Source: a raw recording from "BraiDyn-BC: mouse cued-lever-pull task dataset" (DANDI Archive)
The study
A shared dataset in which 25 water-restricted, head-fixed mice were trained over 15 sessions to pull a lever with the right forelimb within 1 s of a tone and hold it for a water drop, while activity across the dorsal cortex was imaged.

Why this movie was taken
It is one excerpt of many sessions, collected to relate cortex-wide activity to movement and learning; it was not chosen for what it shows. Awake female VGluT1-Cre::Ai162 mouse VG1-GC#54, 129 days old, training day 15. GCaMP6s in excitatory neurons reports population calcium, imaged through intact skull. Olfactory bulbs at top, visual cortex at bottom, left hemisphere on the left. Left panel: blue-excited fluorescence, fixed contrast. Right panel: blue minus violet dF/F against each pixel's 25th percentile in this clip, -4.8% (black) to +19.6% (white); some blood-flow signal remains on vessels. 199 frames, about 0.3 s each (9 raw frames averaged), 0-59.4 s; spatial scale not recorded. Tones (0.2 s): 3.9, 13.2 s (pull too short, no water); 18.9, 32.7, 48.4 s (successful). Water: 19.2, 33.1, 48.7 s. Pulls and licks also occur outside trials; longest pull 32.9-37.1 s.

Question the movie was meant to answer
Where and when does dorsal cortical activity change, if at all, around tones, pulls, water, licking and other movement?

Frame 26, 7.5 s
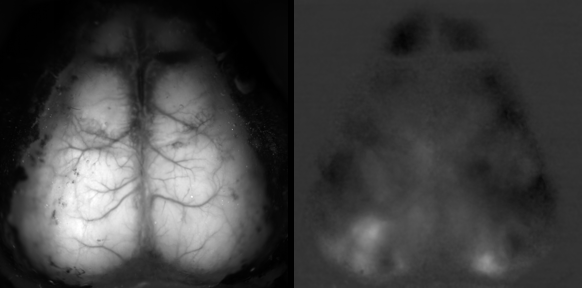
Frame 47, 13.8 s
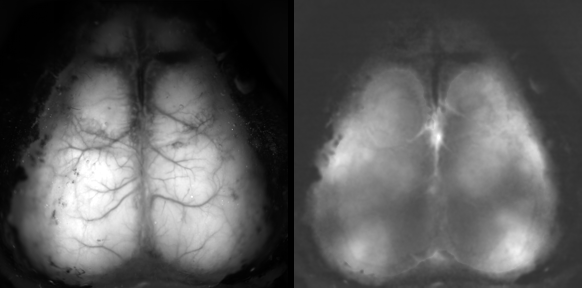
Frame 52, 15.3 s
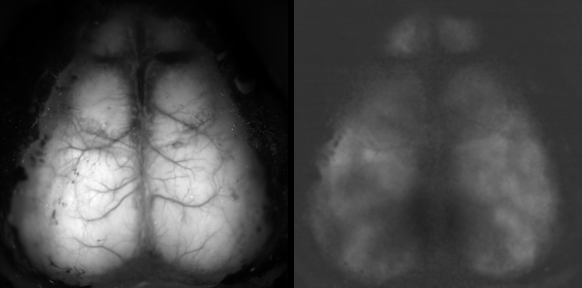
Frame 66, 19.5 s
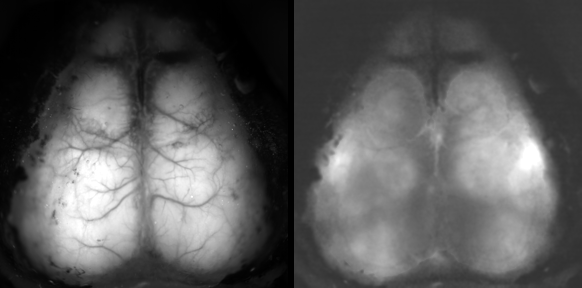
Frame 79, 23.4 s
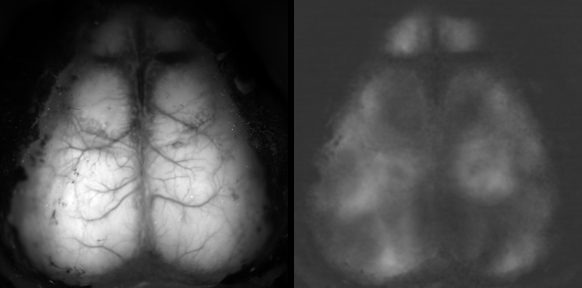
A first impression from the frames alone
One small limb-cortex unit per hemisphere switches down and up on its own, and the left one is also the long-pull patch. Seen: at 7.5-8.4 s a small dark spot sits in right limb cortex while its surroundings are near baseline. After the uncued pull at 8.8 s, the same spot is the bright patch at 9.9 s. On the left, a dark centre lies inside a weakly raised ring at 25.2 s and is still dark at 25.8 s. At about the same position a compact patch brightens at 31.8 s and again during the long pull (36.0-37.2 s). The notes treat these as unrelated patches. Inference: each may be one functional subfield (a paw or hindlimb representation) that is depressed or silent in one hemisphere while neighbouring limb cortex is active, and that later engages with lever contact or posture. The right-sided dip before a pull could be a withdrawal of drive before movement, but that is one case.

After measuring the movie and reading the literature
Small limb-cortex spots partly act alone
In one mouse, a small spot in each half of the touch cortex was at times dimmer and at other times brighter than the cortex around it, and similar spots were found at nearly the same places in two other sessions; this fits the known body map, but the body part and any link to lever pulls remain untested or unrepeated.

The mouse somatosensory cortex carries a body map with small limb fields. The first reader saw a spot on each side turn dark and later bright at the same place. On 2 of 2 sides the dark and bright centres agree within about 3 px, and the contrasts, 1.3-2.5% against the surrounding ring, exceed trace noise of about 0.2%. This rests on one dark and one bright episode per side.

Tests that could not be run come first: no paw stimulation, limb tracking, atlas overlay, true violet channel or whole session was available. Body part and mechanism are untested.

Could processing make the spots? Smoothing by 1 px is too small to create them, and mean or median baselines leave the contrasts nearly unchanged. Averaging nine frames hides timing below 0.3 s, and a 59 s excerpt gives few events. Subtraction matters on the right: reconstructed violet supplies half or more of that dark contrast. The left events are mainly in blue, but clipping prevents the same check during the long pull.

The long-pull patch is partly a different thing. It starts medially, becomes larger, and overlaps the left dark spots by only 0.22-0.35 later in the pull. It emerges about 3 s into the one long pull and outlasts it, which argues against simple lever contact.

Positional stability is the strongest result, for this mouse only. In its two other sessions, 32 of 36 ICA tests place a component within 5 px, against chance of 0.03-0.11. The main clip passes only 10 of 18, and day 10 misses the left site with 25 components. These runs share data and are not independent. In three other mice, unregistered, the left site matches in 2 and the right in 0; generality is not shown.

'On its own' is too strong: centre and ring correlate at 0.98-0.99. Compact dark episodes repeat clearly only on the right in day 10. A right pre-pull dip appears in the main clip (9 of 12 pulls, p = 0.011, one of six tests) but in neither other session (p = 0.25 and 0.62). 'Depressed' is unproven, since the same sites go lower at other times.

A fixed subfield, plausibly hindlimb from a guessed scale and published coordinates, explains most of this. The nearest opened paper, PMC7179949, already reports session-consistent local components including limb regions. What remains new is a pair of brief episodes in one animal. The passages of the source paper read do not describe them.

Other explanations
1. Blood-flow or subtraction artefact. FOR: violet supplies half or more of the right dark contrast; clipping prevents a check of the pull patch. AGAINST: left events are in blue, and violet shows no same-sign blob. 0.08 for everything, 0.3 for a large part of the right dip.

2. Reader's withdrawal of drive before movement, right side. FOR: in this clip pre-pull centre-ring is -0.47 against a circular-shift null of -0.10, p = 0.011, one of six tests (0.07 after Bonferroni); 9 of 12 pulls are below the clip median, and it stays -0.38 without the 8.8 s pull. AGAINST: day 14 +0.43 against +0.54, p = 0.25, 8 of 15 below; day 10 +0.05 against +0.01, p = 0.62, 4 of 11 below. 0.12.

3. Reader's lever-contact patch, left. FOR: appears during the only long pull. AGAINST: late start, outlasts release; changes after other pulls have no consistent sign. 0.2.

4. Chance overlap of moving blobs. FOR: compact blobs are common, and left bright blobs are not enriched in this clip. AGAINST: stationary centres and 32 of 36 position tests. 0.1.

5. Baseline choice. AGAINST as cause of the contrast: mean and median baselines give the same centre-ring values. It still limits the word 'depressed': dark centre values are -1.2 to -2.9%, while the site reaches -4.8% at other times. 0.05 as the whole cause.

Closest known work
Nearest: PMC7179949 (LocaNMF; opened, passages). Same: localized wide-field components, with lower-limb and upper-limb regions distinguished, consistent across sessions of a mouse; bilateral upper-limb modulation at lever grab. Differs: atlas-constrained; no single-event dimming in the passages read. Left as new: only these particular dark and bright episodes in one mouse.

PMC10174627 (ICA domains; opened, passages). Same: about 115 domains per hemisphere, smaller and rounder in primary sensory cortex; it also warns that short recordings give larger, less stable components. Differs: no limb spot around pulls in what was read.

PMC10097678 (opened, passages). Hindlimb and forelimb S1 coordinates; differs: passive displacement and silencing.

PMC5328594 (opened, passages). Forelimb, hindlimb and trunk S1 named separately, paw stimulation used; differs: spike-triggered maps.

PMC6814845 and PMC11116703: not opened, abstracts only.

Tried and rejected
- Pre-pull dip: nominally present on the right in the main clip (p = 0.011 of six tests), absent in 2 of 2 other sessions.
- Repeat in other mice: earlier count of 3 of 3 pairs withdrawn. Nearest components are 3.2, 8.0, 3.6 px (left) and 8.5, 10.8, 12.7 px (right); right chance is 0.20-0.44. Only 5 of 17 left components have any mirror partner within 8 px.
- A single ICA setting: replaced by 27 whole-cortex runs, with failures reported. The earlier 0.3-4 px distances came from one 30-component run.
- Body load against centre-ring: weak and inconsistent.
- Left/right centre-ring correlation: -0.01, 0.35, 0.66 in three sessions; unilateral independence is not constant.
- Violet check of the pull patch: impossible because of clipping.

